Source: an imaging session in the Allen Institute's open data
# In a mouse that barely stopped running, layer 5 answered faint patterns as strongly as bold ones

Layer 5 pyramidal cells carry much of the output of the visual cortex, to other cortical areas and to the striatum, thalamus and midbrain. One would expect that output to grow as an image gets clearer. In this mouse it did not. A quarter of the visually driven cells fired most for stripes of only 5 or 10% contrast, and were nearly silent when the same stripes appeared at 80%. As contrast rose, activity passed from one set of cells to another, and the total over a two-second view did not increase.

The animal's behaviour was unusual too. She ran for 99.7% of the hour, at a median of 23 cm/s, and covered about 900 m. Everything below therefore describes the cortex of a running animal, in one session in one mouse.

## The cells and the experiment

The mouse was a four-month-old female whose layer 5 excitatory neurons (the Rbp4 line) made the calcium indicator GCaMP6f. The line labels several kinds of projection neuron, which cannot be told apart here. A two-photon microscope followed a patch of primary visual cortex 0.4 mm across, at eight depths, 9.5 times a second.

Four planes, 296 to 370 µm deep, cut through the top of layer 5. They held 139 active neurons, counting once any cell seen in more than one plane. The other four lay in layer 1, 20 to 35 µm deep, where these cells spread the tufts of their long apical dendrites. Those planes gave no usable single cells, only the pooled glow of fine dendrites and axons, called neuropil.

The mouse was head-fixed on a disc and had no task. Drifting gratings appeared for 2 s, with 1 s of grey between them, moving in one of eight directions. In one 14-minute block they drifted at one cycle per second (1 Hz) and contrast varied from 5 to 80%. In the next, contrast stayed at 80% and drift rate varied from 1 to 15 Hz. Six minutes of grey followed, and then both blocks were repeated. There were 1,120 trials, of which 27 were blank.

Response sizes below are percentage changes in fluorescence. "Activity" means calcium events inferred from that fluorescence, a rough stand-in for firing.

## A quarter of the driven cells prefer faint gratings

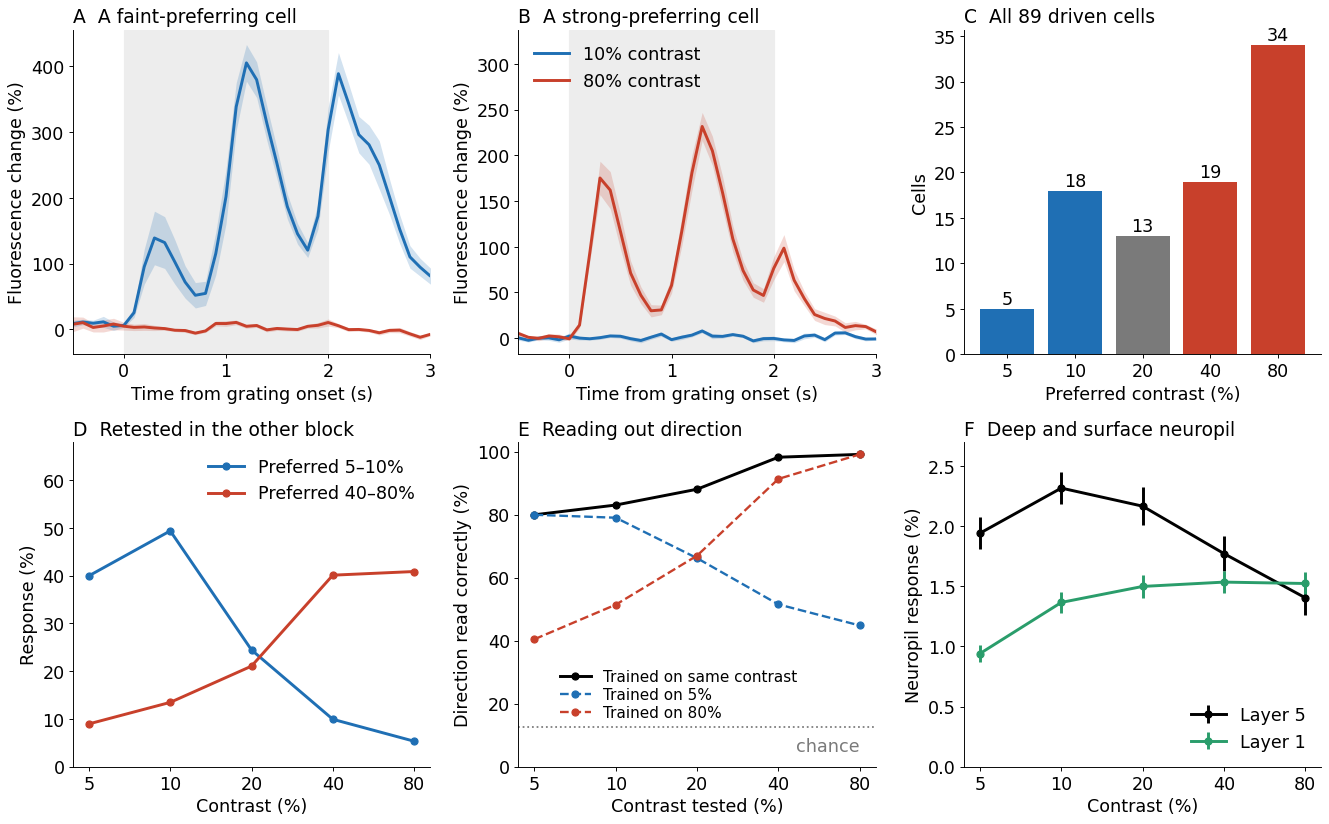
*Contrast preference. A and B show two clear examples at their preferred directions; the grey band marks the grating and the ripples follow its drift. C to F summarise the population. Shading and error bars are standard errors across trials.*

The contrast series reliably excited 89 of the 139 cells. Of these, 23 (26%) responded best at 5 or 10% contrast, 13 at 20%, and 53 at 40 or 80%. The faint-preferring cells were not weak responders. Their median best response, about 50%, was as large as that of the strong-preferring cells, and the two groups were similarly selective for orientation. Yet at 80% contrast the typical faint-preferring cell gave less than a tenth of its best response.

The preference held up on fresh trials. Cells that preferred faint gratings in one block responded in the other block with an average of 49% at 10% contrast and 5% at 80% contrast. All 23 kept their preference when no correction was made for surrounding neuropil. Running speed did not differ between contrasts, and the preference was present on both slower and faster trials. These cells were scattered among the others, and 19 of them lay in the two deepest planes, so they were not just strays from the upper border of the layer.

They were not always indifferent to strong patterns. Ten of the 23 responded to some 80% grating in the drift-rate blocks. Most did so weakly, but three responded more to a fast, strong grating than to their best slow, faint one. For those cells the preferred contrast may depend on speed.

This result departs from earlier work. Millman and colleagues (eLife, 2020) used the same mouse line, a similar depth and similar gratings, though contrasts here are nominal and the screens may have differed. They found cells preferring low contrast in layers 2/3 and 4, but almost exclusively cells preferring high contrast in layer 5. They also found that VIP interneurons, which inhibit other inhibitory cells, respond to faint gratings, especially during running. Somatostatin interneurons, which inhibit pyramidal cells, respond to strong ones.

That circuit offers a plausible mechanism. A faint grating would excite a sensitive pyramidal cell while its inhibition is held off, and a strong grating would recruit enough inhibition to close it down. My guess is that sustained running extended this regime into layer 5. Acetylcholine might help, since it signals locomotion and increases the responsiveness of layer 5 cells (Yogesh and Keller, eLife, 2024). But this mouse provided no rest period for comparison.

VIP cells favour front-to-back motion and the directions next to it. Assuming the standard screen layout, the faint-preferring cells leaned the same way. About half preferred a direction within 45° of front-to-back and few the reverse, whereas the strong-preferring cells showed no bias. The match was loose, since about a third preferred vertical motion.

## Contrast changes which cells fire more than how much they fire

Averaged over all cells and directions, the response was 2.9% at the lowest contrast, peaked at 3.6% at 10% contrast, and fell to 1.8% at the highest. Among the driven cells, gains and losses nearly cancelled, giving 4.7% at 10% contrast and 4.0% at 80%. Most of the fall came from the remaining, undriven cells, whose ongoing activity was roughly halved by the strongest gratings. The safe conclusion is that an eightfold rise in contrast brought no gain in summed output.

The faint response carried real information. From a single trial at 5% contrast, a simple readout of the population named the correct direction out of eight 80% of the time, where chance is 12.5%. Nearly all its errors confused a direction with its opposite. At 80% contrast it was right 99% of the time, so stronger gratings still gave a more reliable signal.

The two codes overlapped only in part. A readout trained on the strongest gratings scored 40% on the faintest, and one trained on the faintest scored 45% on the strongest. A downstream neuron could therefore learn contrast from which cells were active, but would need to listen to both groups to follow motion well in all conditions. Shared inhibition that grows with the total input could produce this arrangement, with newly recruited cells displacing the more sensitive ones.

The division was fairly stable. The two contrast blocks began 34 minutes apart, and running speed rose from 16 to 29 cm/s between them. Even so, 87% of the driven cells kept their preferred contrast to within one step, against 54% expected by chance, and 78% kept their preferred axis of motion. There was some drift: a cell's full tuning pattern correlated at a median of 0.71 between blocks, compared with 0.82 between interleaved trials.

## The surface neuropil does not share the decline

The neuropil around the cell bodies behaved like the cells. Its response fell from 2.3% at 10% contrast to 1.4% at 80% (panel F above). The neuropil in layer 1, imaged at the same time, did not. It rose from 0.9% at the lowest contrast to 1.5% at 20%, and stayed there. In all four surface planes, and in both blocks, the strongest gratings beat the faintest.

This is mildly surprising, because calcium signals in the tufts of layer 5 cells are known to be closely coupled to those in their cell bodies (Francioni and colleagues, eLife, 2019). So small and mixed a signal could, however, hide the shutdown of particular tufts.

One explanation is that the two depths sample different cells. Layer 1 also contains tufts from neurons deeper than any imaged here, and labelled axons from elsewhere. If those prefer high contrast, the taste for faint patterns may belong mainly to upper layer 5. That is a guess, since no tuft was traced to its own cell body.

## Strong gratings excite and then suppress, and fast ones begin by suppressing

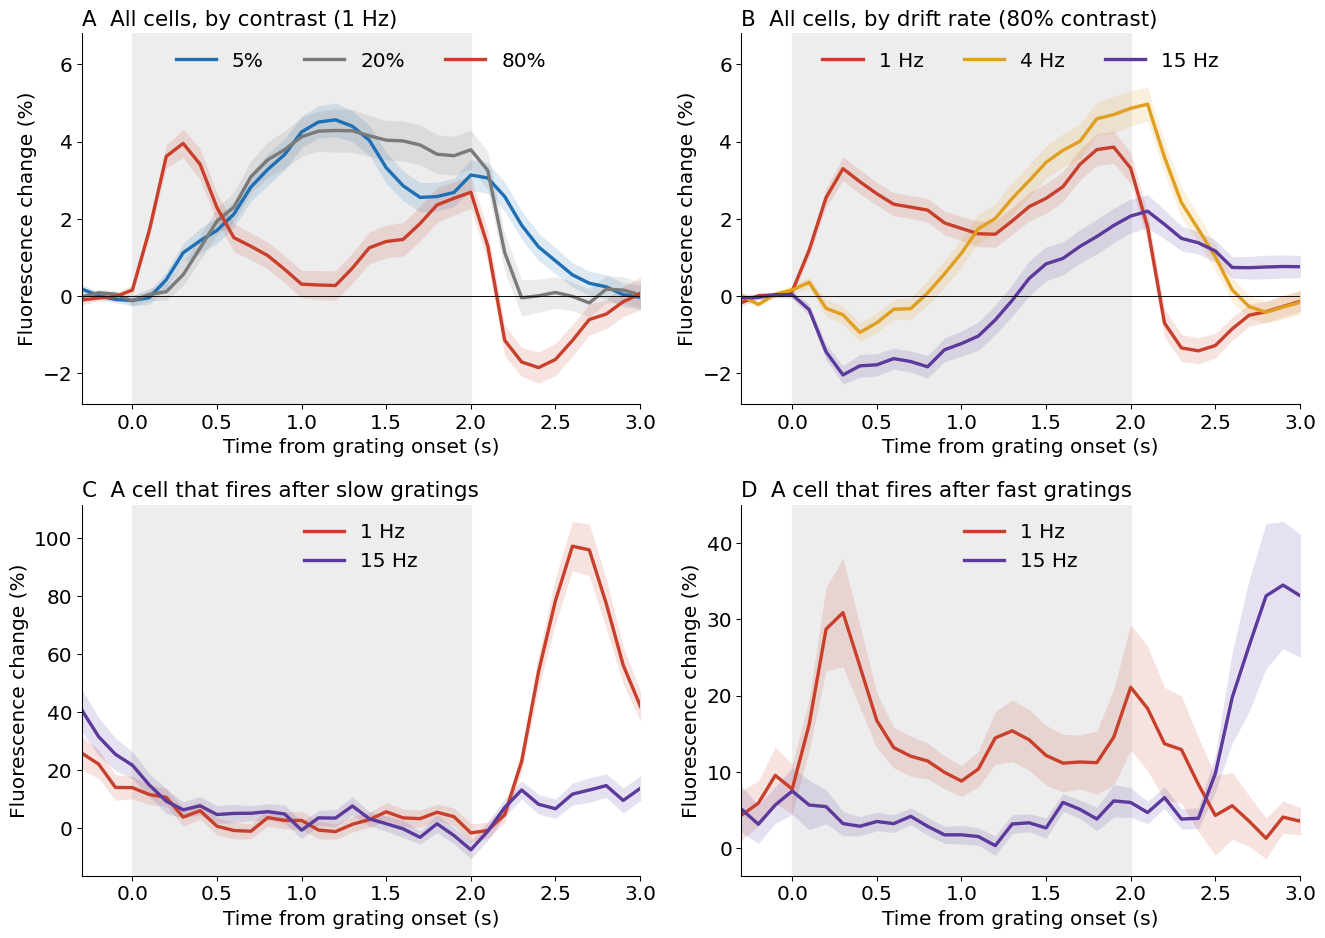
*Timing. The grey band marks the grating. A and B average all 139 cells. C and D show two single cells, averaged over all directions.*

Contrast reshaped the response in time. At 80% contrast the population reached half its peak in about 0.1 s and peaked at 0.3 s. It then fell almost to baseline by 1.1 s, with the grating still on, before rising again. The strong-preferring cells lost only about a third of their early response; the average sank so far because the other cells dropped below baseline. At 5% contrast the population took 0.6 s to reach half its peak and was highest at 1.2 s, just when the strong response was at its lowest. Strong gratings thus won the first half second and faint gratings won the next. The trough was not fixed: the same strong grating shown in the drift-rate blocks lost only half of its early peak.

Drift rate changed the sign of the early response. Between 0.2 and 0.5 s after onset, fluorescence rose by 2.9% at 1 Hz and 1.4% at 2 Hz. It fell by 0.6% at 4 Hz, 1.6% at 8 Hz and 1.8% at 15 Hz, against 0.3% on blank trials. Early activity at 15 Hz was about half that on blank trials. The dip appeared in both blocks and survived full subtraction of the neuropil. By that measure, 15 Hz gratings dimmed 22 cells and brightened 4, whereas 1 Hz gratings brightened 34 and dimmed 12.

Excitation came later. The population climbed back through baseline after 0.8 s at 4 Hz and after 1.4 s at 15 Hz, and by the end of the trial 4 Hz gave the largest response of any rate. Of the 67 cells driven in these blocks, 33 preferred 1 Hz and 26 preferred 4 Hz or more. The latter took a median of 1.1 s to reach half their peak, against 0.6 s for cells preferring 1 or 2 Hz. The delay belonged to the stimulus and not to the cells. Fast-preferring cells that also answered 1 Hz gratings did so in 0.3 s, and slow-preferring cells needed about a second at 4 Hz and above.

Slow accumulation of calcium can exaggerate a late rise, but it cannot create an initial dip. A probable explanation is that inhibitory cells follow fast gratings better than the pyramidal cells do, and that their effect wanes over the following second. Reduced input from earlier stages of the visual pathway would look the same.

## Some cells report what has just disappeared

When a strong grating ended, 28 cells (20%) became more active. In half of them the rise did not clearly exceed their level on blank trials, as if they had simply been released from suppression. The other 14 overshot that level, typically peaking 0.6 to 0.7 s after the grating vanished.

These responses were selective. In 12 of the 14 cells, their size depended on how fast the vanished grating had moved. Six cells fired most after 1 or 2 Hz, two after 4 Hz, and six after 8 or 15 Hz. Thirteen favoured the same extreme, 1 or 15 Hz, in both blocks. One cell was silent throughout a slow grating and then doubled its fluorescence on the grey screen (panel C above). Another responded to the start of slow gratings and to the end of fast ones (panel D).

Cortical responses to a sudden halt in visual motion are known to be enhanced by running, and can be explained by ordinary stimulus tuning without any prediction of self-motion (Muzzu and Saleem, Cell Reports, 2021). Here, some cells may be inhibited by a particular range of drift rates and rebound when that inhibition lifts. But few of the overshooting cells were measurably suppressed beforehand, and about a third were already active late in a fast grating, so their burst may partly continue that response. After slow gratings, a retinal afterimage could also contribute.

## Many cells wake slowly on a grey screen

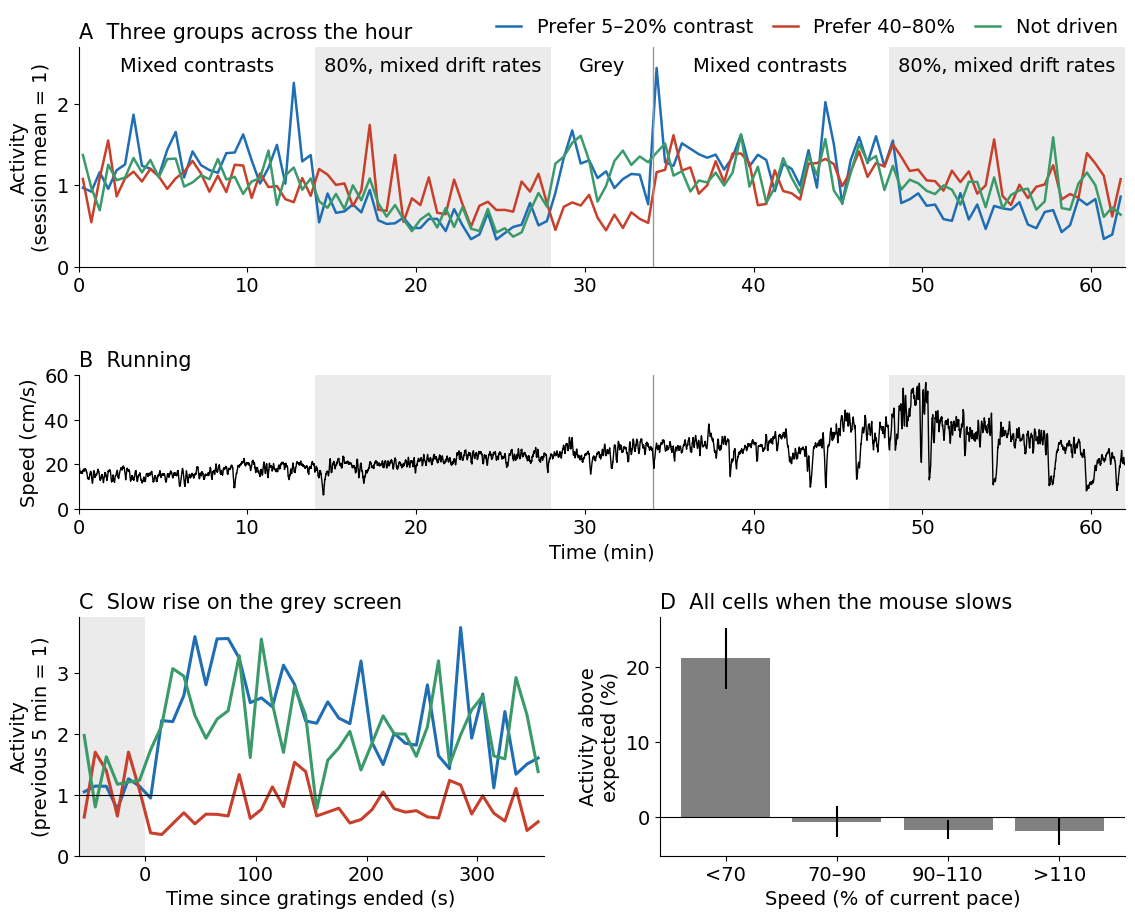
*Slow changes. In A and C, blue combines the cells preferring 5, 10 and 20% contrast, and green shows cells that the contrast series did not excite. In D, activity is compared with that expected for the same stimulus and block.*

During the six minutes of grey, summed activity was 31% higher than during the blocks in which every grating had 80% contrast. Yet slightly more than half the cells were less active on grey. Those blocks also included grey gaps and weakly effective fast gratings; a strong 1 Hz grating evoked about as much activity as the long grey screen.

A cell's contrast preference predicted its part in this. On average, the 36 cells preferring 20% or less were nearly as active on grey as in the mixed-contrast blocks, and twice as active as in the high-contrast blocks. Their median activity on grey was 2.8 times that of the strong-preferring cells. This suggests that they sit close to firing threshold, where a faint grating is enough to drive them.

In the first 10 s of grey, the strong-preferring cells dropped to about 40% of their previous activity, while the lower-contrast group hardly changed. That group doubled its activity by 20 s, averaged three times its previous level between 30 and 120 s, and eased to twice that level in the final two minutes. A few vigorous cells made the peak; the typical cell doubled its activity and stayed there. The undriven cells also climbed, to about 2.5 times their previous level, and the strong-preferring cells recovered to about 80% of theirs. Running speed changed little.

The delay is far longer than inhibition from a single grating should last. It suggests a widespread recovery from adaptation built up over 14 minutes of high contrast. Consistent with a slow process, the contrast of the single preceding trial had no detectable effect on the responses of the lower-contrast cells. They were also quiet in the 20 s of grey that opened the session, so their later activity may be partly an after-effect and not their resting state. This transition happened only once, and an unseen change in arousal could have contributed.

## Layer 5 becomes more active when the mouse slows

Running is generally found to raise visual responses relative to rest. Within continuous running, the relation here went the other way. On 78 trials the mouse dropped below 70% of her current pace, on average from 27 to 14 cm/s. Population activity on those trials was about a fifth higher than expected for the stimulus and block, an excess that never arose when the running record was shifted in time. Twenty-eight cells were reliably more active at lower relative speed, and only four at higher speed.

The increase was 20% for a cell's best stimuli, 27% for its other stimuli and 35% in the grey gaps. Speeding up beyond the current pace had little effect. Nor was the effect constant. It averaged only 9% over the first three blocks and reached 39% in the last, which held half the slow trials and in which hard running was broken by abrupt slowdowns.

One possibility is that responsiveness peaks at moderate arousal, and that hard running carried this mouse past the peak, although activity did not fall as her pace nearly doubled over the hour. Another is that breaking stride comes with a change of attention, posture or gaze that itself excites the cells. No pupil or eye measurements were available to separate these. The neuropil brightened as well, so tissue movement or blood flow may add to the effect, although neither readily explains larger responses to each cell's own preferred gratings.

## What this suggests about the circuit

In this animal, upper layer 5 contained cells that were active on a blank screen, sharply tuned to faint patterns and quiet during strong ones. Beside them lay cells that responded little until contrast was high. Suppression shaped the output as visibly as excitation did: it accompanied the handover between these groups, quietened cells that the gratings did not drive, and opened the response to fast motion. That local interneurons cause this suppression is an inference, because none were recorded. The most useful next test would be to watch the same cells while the mouse stands still. If running is what creates the preference for faint patterns, that preference should then weaken or disappear.

